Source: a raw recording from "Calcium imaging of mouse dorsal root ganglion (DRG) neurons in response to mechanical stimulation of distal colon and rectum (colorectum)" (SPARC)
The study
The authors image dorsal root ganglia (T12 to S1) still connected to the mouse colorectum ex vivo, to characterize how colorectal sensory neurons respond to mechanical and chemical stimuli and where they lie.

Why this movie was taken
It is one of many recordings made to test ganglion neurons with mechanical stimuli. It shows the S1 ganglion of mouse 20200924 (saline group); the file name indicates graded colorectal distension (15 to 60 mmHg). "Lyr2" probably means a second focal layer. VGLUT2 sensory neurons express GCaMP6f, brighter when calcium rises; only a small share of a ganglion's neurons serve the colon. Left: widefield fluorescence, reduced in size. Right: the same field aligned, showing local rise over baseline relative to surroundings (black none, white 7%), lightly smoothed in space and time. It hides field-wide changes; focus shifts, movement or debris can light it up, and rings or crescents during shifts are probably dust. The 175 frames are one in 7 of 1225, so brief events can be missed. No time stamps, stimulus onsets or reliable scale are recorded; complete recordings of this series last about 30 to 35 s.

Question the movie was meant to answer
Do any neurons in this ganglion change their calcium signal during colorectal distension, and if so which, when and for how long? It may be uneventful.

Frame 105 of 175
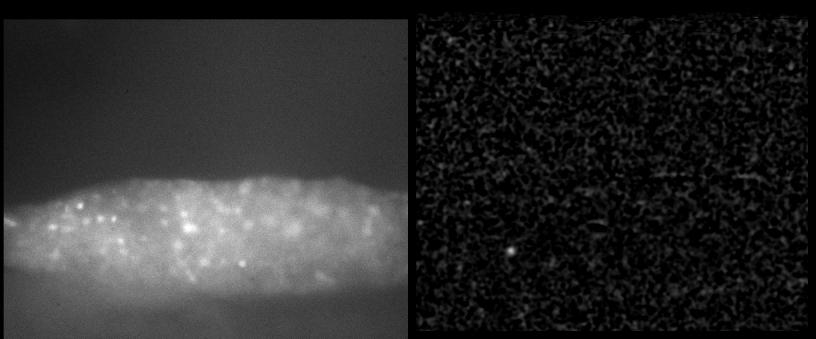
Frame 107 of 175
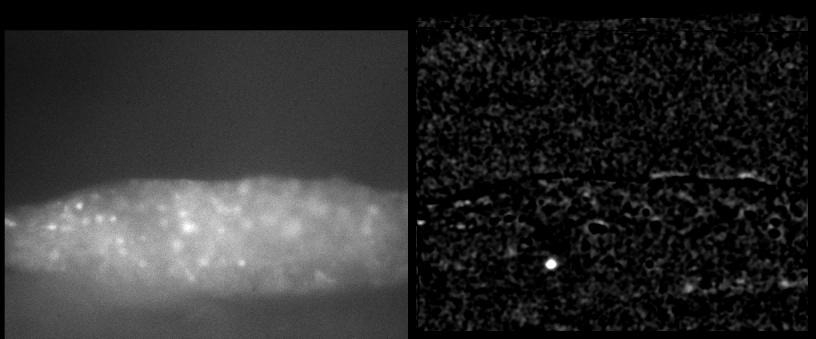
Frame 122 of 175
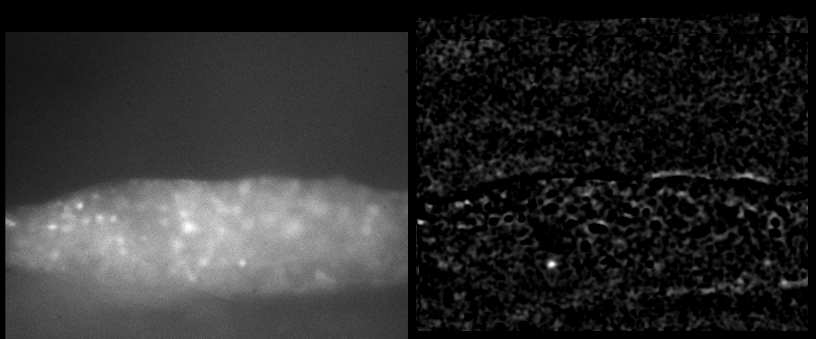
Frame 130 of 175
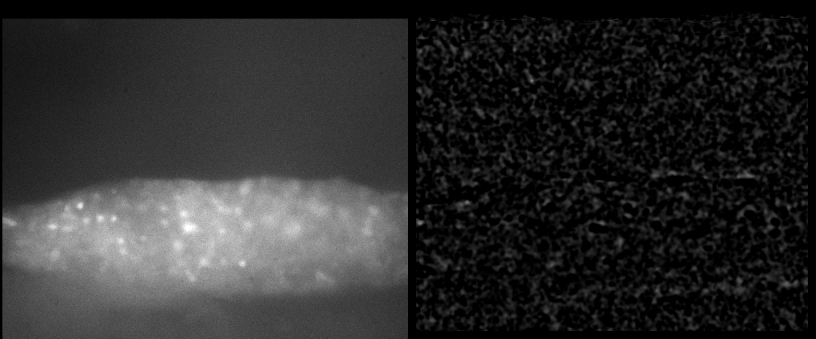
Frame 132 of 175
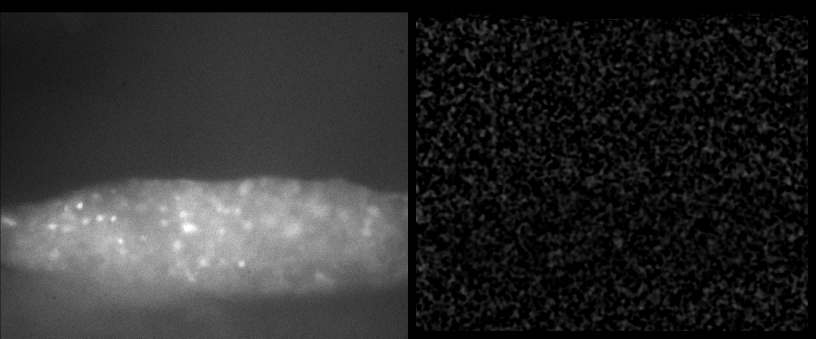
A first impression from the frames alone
A neuron silent through three pulls fires strongly at the fourth and adapts almost to baseline before release. Seen: no signal at this soma during the three smaller displacements. It then rises sharply as the ganglion reaches its farthest position, peaks near 24% (earlier notes) within about a second, sags, and falls to about 2% while position, margin streak and dark-centred rims persist. The signal fills the soma, so a rim artefact does not explain it. Known: high-threshold muscular colorectal afferents are common at S1 (PMC6513768). Inference: an adapting high-threshold stretch afferent with an all-or-none jump between the third and fourth step. Other options are a cell driven by traction on the nerve or ganglion, which is also greatest here, or a coincident burst. Recordings of this ganglion in other focal layers reportedly show no comparable response.

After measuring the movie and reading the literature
One nerve cell flashed once at strongest stretch
While a mouse's lower bowel was apparently inflated in four growing steps, one sensory nerve cell stayed dark for three and then lit up for about two seconds as the largest began, but it did not do so in two other recordings of the same ganglion, so what set it off is not known.

The explanation first fails one test: the event appears in 1 of 3 recordings of this ganglion. Lyr1 and Lyr3 contain the same spot (registration 0.94 and 0.97) and move through the same four steps, yet show nothing at it, to about 7% of its size. When I added the event to those movies it was recovered even with extra blur as wide as a soma, and lost only at about 12 px or more. Focus does differ between layers at step 4, so strong defocus remains possible, as does desensitisation between ramps. Another cell, an early responder, does fire in both Lyr2 and Lyr3.

The event itself is real. One soma is indistinguishable from its surroundings through three displacements, averaging within 0.2% of rest. At the fourth and largest it goes from 0.3% to 16% in two kept frames, peaks at 22%, is still about 17% at frame 116, and is down to 2.4% at frame 129, before the ganglion springs back. It is the strongest transient in the recording.

It is not an optical accident. Blur and displacement hold nearly steady while the signal falls eightfold; the spot is filled, about one soma wide, and fixed to the tissue. Keeping one frame in seven cannot make an event of more than twenty kept frames.

"Adapts" needs care. After frame 116 the fall is exponential, about five kept frames, or one second if the recording lasts 35 s. GCaMP6f in these somata is reported to return to baseline in one to two seconds. The likeliest course is a burst of about two seconds followed by indicator decay. The published steps last 5 s, so activity ended during the hold, but its firing pattern is unmeasured.

What drove the cell is untested. The four displacements match the published 15, 30, 45 and 60 mmHg sequence, but there is no pressure log, traction control or nerve block. Of four clear transients in this movie only this one starts with a step; four random starts would give at least one such match to any step about a quarter of the time, and to step 4 about 7%. I put a high-threshold colorectal afferent at 42%, coincidence at 32% and traction at 20%. A fixed threshold and an all-or-none jump are not supported by one event.

High-threshold muscular afferents, silent at low and active at noxious pressure, are already described at S1 by this group with this method (PMC6513768). A review gives distension thresholds above 40 mmHg for serosal/vascular afferents. All that would be new is the early stop at the top step, in one cell, once. The search was limited and the source figures could not be seen. Interest is modest.

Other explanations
(1) Coincidental spontaneous burst: about 32%, raised after the repeat and injection tests. For: no repeat; of 4 clear transients in this movie (z over 8) only 1, this one, starts within 2 frames of a step, the others starting at frames 16, 97 and 155. With four events, a chance that at least one starts within 2 frames of step 4 is about 7%, and of any step about 25% (my calculation from the counts, assuming random starts). Against: it is also the largest event and sits on the largest step. (2) Traction on nerve or ganglion, or an afferent of another pulled tissue: about 20%. For: same timing and greatest displacement. Against: displacement was as large in Lyr1 and Lyr3 without a response, and the signal ends while displacement holds. (3) Focus, movement, dust or debris: about 4%. Sharpness and displacement barely change while the signal falls about 8-fold; the spot is filled and stationary. (4) Unidentified: about 2%.

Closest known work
Nearest: PMC6513768 (opened), same lab and method; 45.5% of classified S1 colorectal afferents were HT muscular; same four steps. Same: S1 somata silent at low and active at noxious pressure. Differs: no adaptation within a step and no 60-mmHg-only group in the passages read; it gives the 1-2 s return of GCaMP6f to baseline. Left as new: only the early stop at the top step, in one unreplicated event. PMC7991386 (opened): same classes and distension method, 456 neurons; single-spike transient lasts 1.31 s. PMC6288476 (review, opened in passages): serosal/vascular afferents, in pelvic and splanchnic nerves, respond to distension above 40 mmHg; mesenteric ones often adapt rapidly with noxious thresholds but are stated to be specific to the splanchnic route, so not expected at S1. PMC3791392 (opened in passages): firing of rectal afferent endings in mouse colon; high-threshold classes appear only as background in the passages seen.

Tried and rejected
Against the reading: no repeat in Lyr1 or Lyr3, and injected events would have been seen unless strongly defocused; 3 of 4 clear transients in the movie do not start with a step. Lyr1 shows a 1-1.5% rise at the mapped site in step 4, but it lasts until release and its template z is 1.2-1.4, so I do not count it. Focus or movement artefact: rejected on sharpness, displacement, centroid and filled shape. The right panel is clipped at 255 for frames 107-118, so I used the left panel, peak ROI mean 193. Cell G (281,332) follows displacement almost identically in two layers, taken as an edge artefact. Events in 20200930 S1 that start at 107-108 and end at 130 follow displacement without decay, and several share frames 150-152; I took these as probable movement. Ratio maps in a check that failed to render were not used.

